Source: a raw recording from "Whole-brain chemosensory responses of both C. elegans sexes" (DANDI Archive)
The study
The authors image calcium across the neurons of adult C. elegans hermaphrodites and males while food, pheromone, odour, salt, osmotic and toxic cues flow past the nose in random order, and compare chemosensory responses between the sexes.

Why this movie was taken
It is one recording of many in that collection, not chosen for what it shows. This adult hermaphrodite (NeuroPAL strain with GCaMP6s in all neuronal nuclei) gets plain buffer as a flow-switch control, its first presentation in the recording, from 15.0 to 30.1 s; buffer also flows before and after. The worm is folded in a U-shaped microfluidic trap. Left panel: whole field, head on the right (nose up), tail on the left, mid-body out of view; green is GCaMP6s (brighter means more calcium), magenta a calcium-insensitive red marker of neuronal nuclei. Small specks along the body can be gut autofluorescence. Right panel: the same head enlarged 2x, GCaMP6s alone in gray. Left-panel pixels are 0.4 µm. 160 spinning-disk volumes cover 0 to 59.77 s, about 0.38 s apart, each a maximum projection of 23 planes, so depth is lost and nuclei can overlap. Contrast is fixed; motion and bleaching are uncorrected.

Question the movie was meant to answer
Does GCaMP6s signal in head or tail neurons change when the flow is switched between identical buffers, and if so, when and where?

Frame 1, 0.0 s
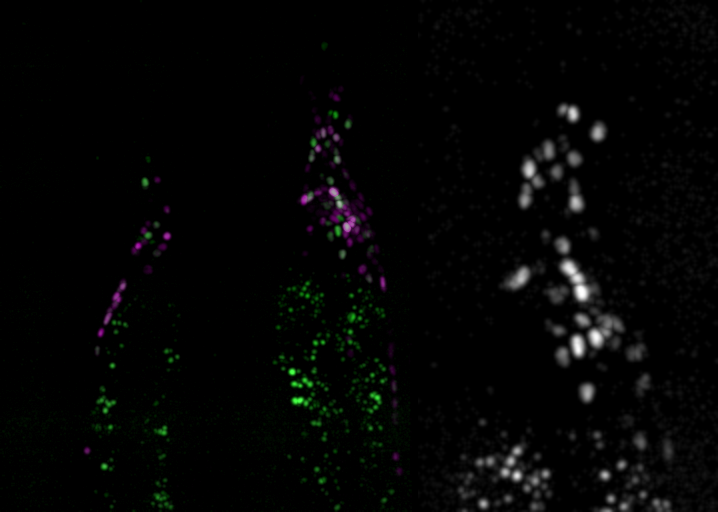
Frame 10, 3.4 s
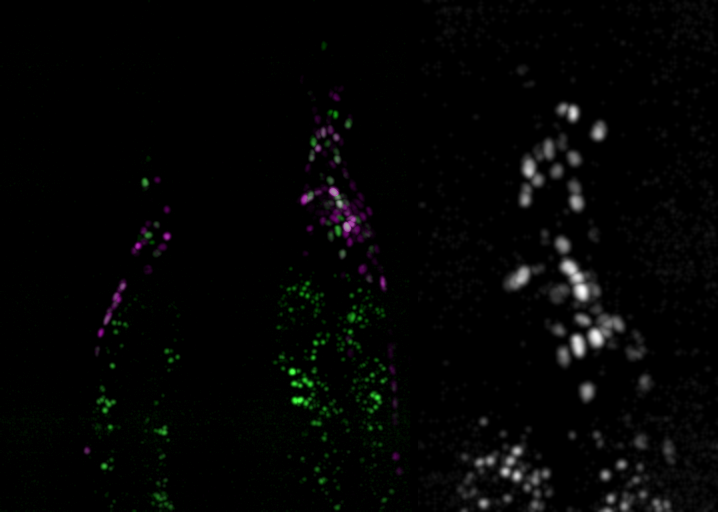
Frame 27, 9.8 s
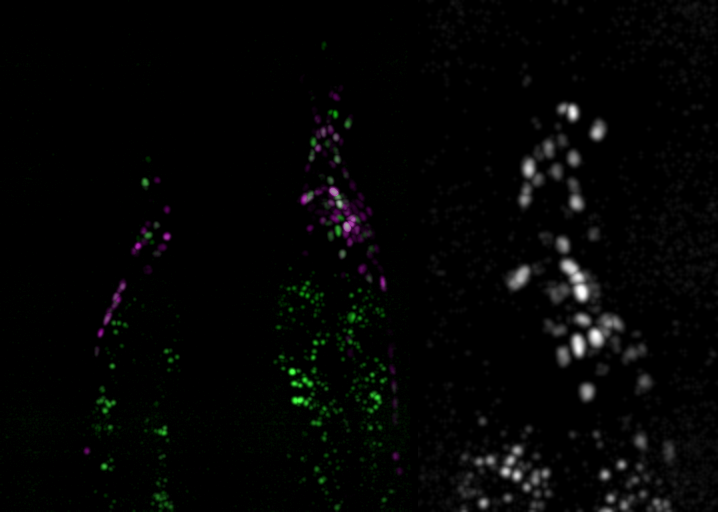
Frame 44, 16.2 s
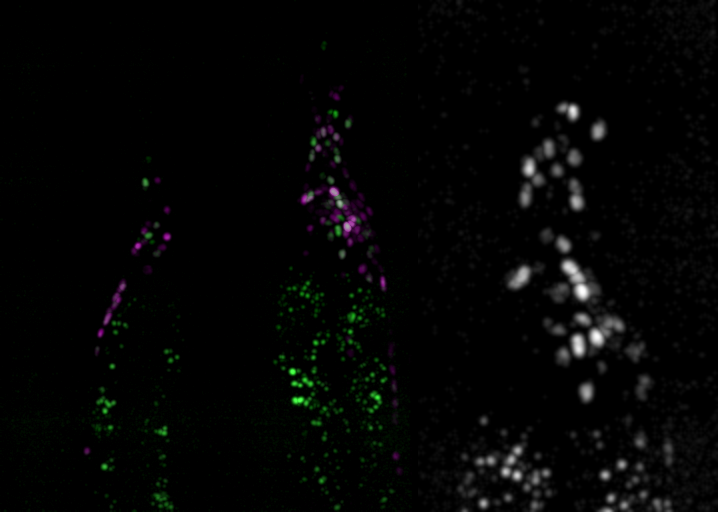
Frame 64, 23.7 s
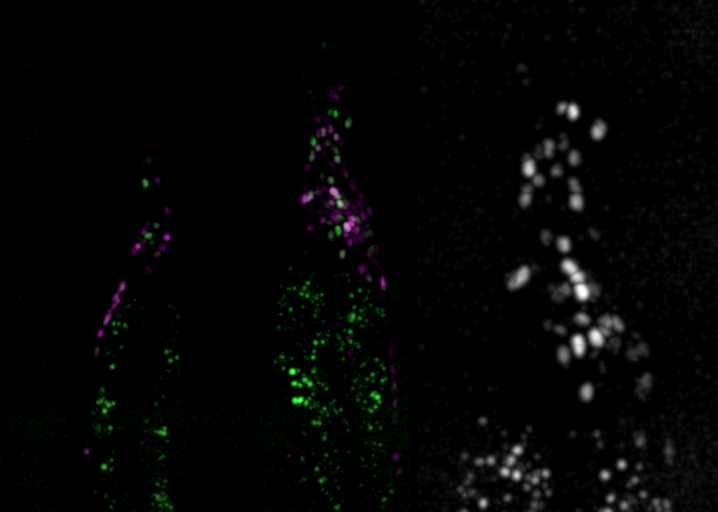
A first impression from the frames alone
The signal labelled as the stable marker carries the calcium-like dynamics, so the channels are probably interchanged. The marker-labelled signal shows two- to threefold transients in single nuclei, while the GCaMP6s-labelled signal shows only weak copies and slow dimming. GCaMP emission has a long-wavelength tail, so a weak copy in a redder channel is expected and the reverse is not. The GCaMP6s-labelled signal is also bright in only a subset of nuclei and nearly missing from the ventral cord, where the marker-labelled signal is strong. That is odd for a pan-neuronal sensor but natural for a NeuroPAL colour subset. One clue points the other way: gut granules are bright only in the GCaMP6s-labelled signal, although such autofluorescence is usually strong in green. If the labels are swapped, a reader following them would wrongly conclude that nothing happened.

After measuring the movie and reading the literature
Calcium and marker colours look swapped in movies
In six worm movies, the colour labelled as an unchanging marker carries the large activity-like signals in most of the head nuclei that change, while the colour labelled as calcium mostly carries a weak copy, so the two labels are probably interchanged.

What could not be tested comes first. The record leaves indicator and excitation fields blank, the paper was not found, and no NeuroPAL stack was available. The swap is therefore an inference from how the two signals behave.

A calcium sensor should change several-fold in active neurons; a reference marker should only pick up spill. In the main movie 3 of 20 unclipped two-colour head nuclei change by more than half in the 'marker' signal (M), and all three change proportionally less in the GCaMP6s-labelled signal (G). So the first reader's transients are real, but 'all nuclei' is too broad, and most nuclei are quiet in both.

Across six movies, 56 of 135 unclipped head nuclei change by more than half in M. In 45 the relative change is larger in M, in 53 the channels correlate above 0.6, and in 53 the absolute change in M is over five times that in G. Yet other nuclei in each movie are bright in G with M/G of only 0.28-0.68, so G leaking into M cannot supply such changes. A 6-7% leak from M into G on top of a constant G level can. The separately rendered gray head panel gives the same traces, so this is not colour mixing.

Several measurements run the other way. Selecting nuclei for change in G, M is larger in only 73 of 135, and among very dim-G nuclei in 4 of 45; near-zero baselines and M clipping probably contribute. Eight nuclei change in G but not M; inspection suggests decay, noise, movement or clipping. Gut granules are brighter in G, although published gut autofluorescence is brightest near GFP emission. Large single-cell rises follow salt (M 7.3-fold, G 1.7-fold) and food (8.5- and 3-fold), but counts of responders barely exceed a placebo window for food and odour, and plain buffer in another worm gives 8 vs 1.

Processing matters. Magenta clips at code 165, so my earlier M values were 1.72 times too low and bright M nuclei look falsely flat. Clipping works against the finding. Maximum projection can hide a dim nucleus behind a bright one; the copy persists where peaks coincide (61 of 67), but projection cannot be fully excluded.

The likely account is that M is GCaMP6s and G a redder NeuroPAL colour, such as those listed in PMC11228852. Which fluorophore, and whether the swap arose at deposit or in movie-making, is untested. This is a probable labelling artefact with practical weight, not new biology.

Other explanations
1. Labels correct, M contaminated by GCaMP spill: about 4%. Against: dM exceeds 5 dG in 53/56 changing nuclei while M/G falls to 0.28-0.68 in other nuclei.
2. Motion, focus or overlap in the projection: about 3% as the main cause. For: some nuclei drift 0.5-1.8 px, the isoamyl alcohol movie shifts up to 2 px, and a bright G cell at another depth can hide a dim one. Against: main-movie shifts are 0.2 px or less; slope is below G/M in 47/56; where the two channels' peaks coincide the copy persists (61 of 67 nuclei with r>0.6, though on the uncorrected M scale, including clipped cells, and with fM>fG in only 43 of 67).
3. Photoconverted red GCaMP with correct labels: about 1%. Published red form has reduced calcium sensitivity (PMC4575167), opposite to what is seen.
4. Display clipping: about 2%. M, not only G, clips: about 0.05% of pixels. Clipping shrinks M changes, so it makes G look more dynamic in bright nuclei such as salt (71,195) and buffer (283,256); it cannot create M's excess. G clips in some frames of the first.

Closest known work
Nearest opened: PMC11228852 (TWISP; passages opened). Same: NeuroPAL plus GCaMP6s worms, each neuron carrying GCaMP6s, tagRFP-T and some of tagBFP2, cyOFP, mNeptune. Different: the passages read report no channel swap. What is left as new is only a labelling problem in these movies.
PMC8657457 (passages opened): CyOFP1-type proteins are excited at 488 nm and can be imaged with green indicators; makes a sparse orange channel plausible, not tested here.
PMC4575167 (passages opened): photoconverted red GCaMP responds with reduced sensitivity; differs because the supposed red channel here responds more.
PMC4931842 (passages opened) and PMC11708769 (passages opened): gut autofluorescence exists in red but is brightest overlapping GFP; bears on the contrary clue.

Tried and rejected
- First-pass statement that M does not saturate: wrong; it clips at code 165. M values and slopes from checks are superseded by a check.
- Leak cap from all bright-G spots: rejected, it included gut granules; redone on head nuclei.
- Stimulus-window counts as proof of a known responder: weakened by the 40 s placebo.
- Selecting nuclei on G (CV>0.08, G>0.5): relative change was larger in M in only 73 of 135 (uncorrected M, clipped included), close to even.
- Nuclei with G<0.3: relative change larger in M in only 4 of 45; G baseline near zero makes this ratio unreliable, but it runs against the claim.
- Nuclei with G 0.3-1: 22 of 46 larger in M, neutral.
- Lag test: zero lag in 4 of 6 movies, -2 and +1 frames in two; inconclusive there.

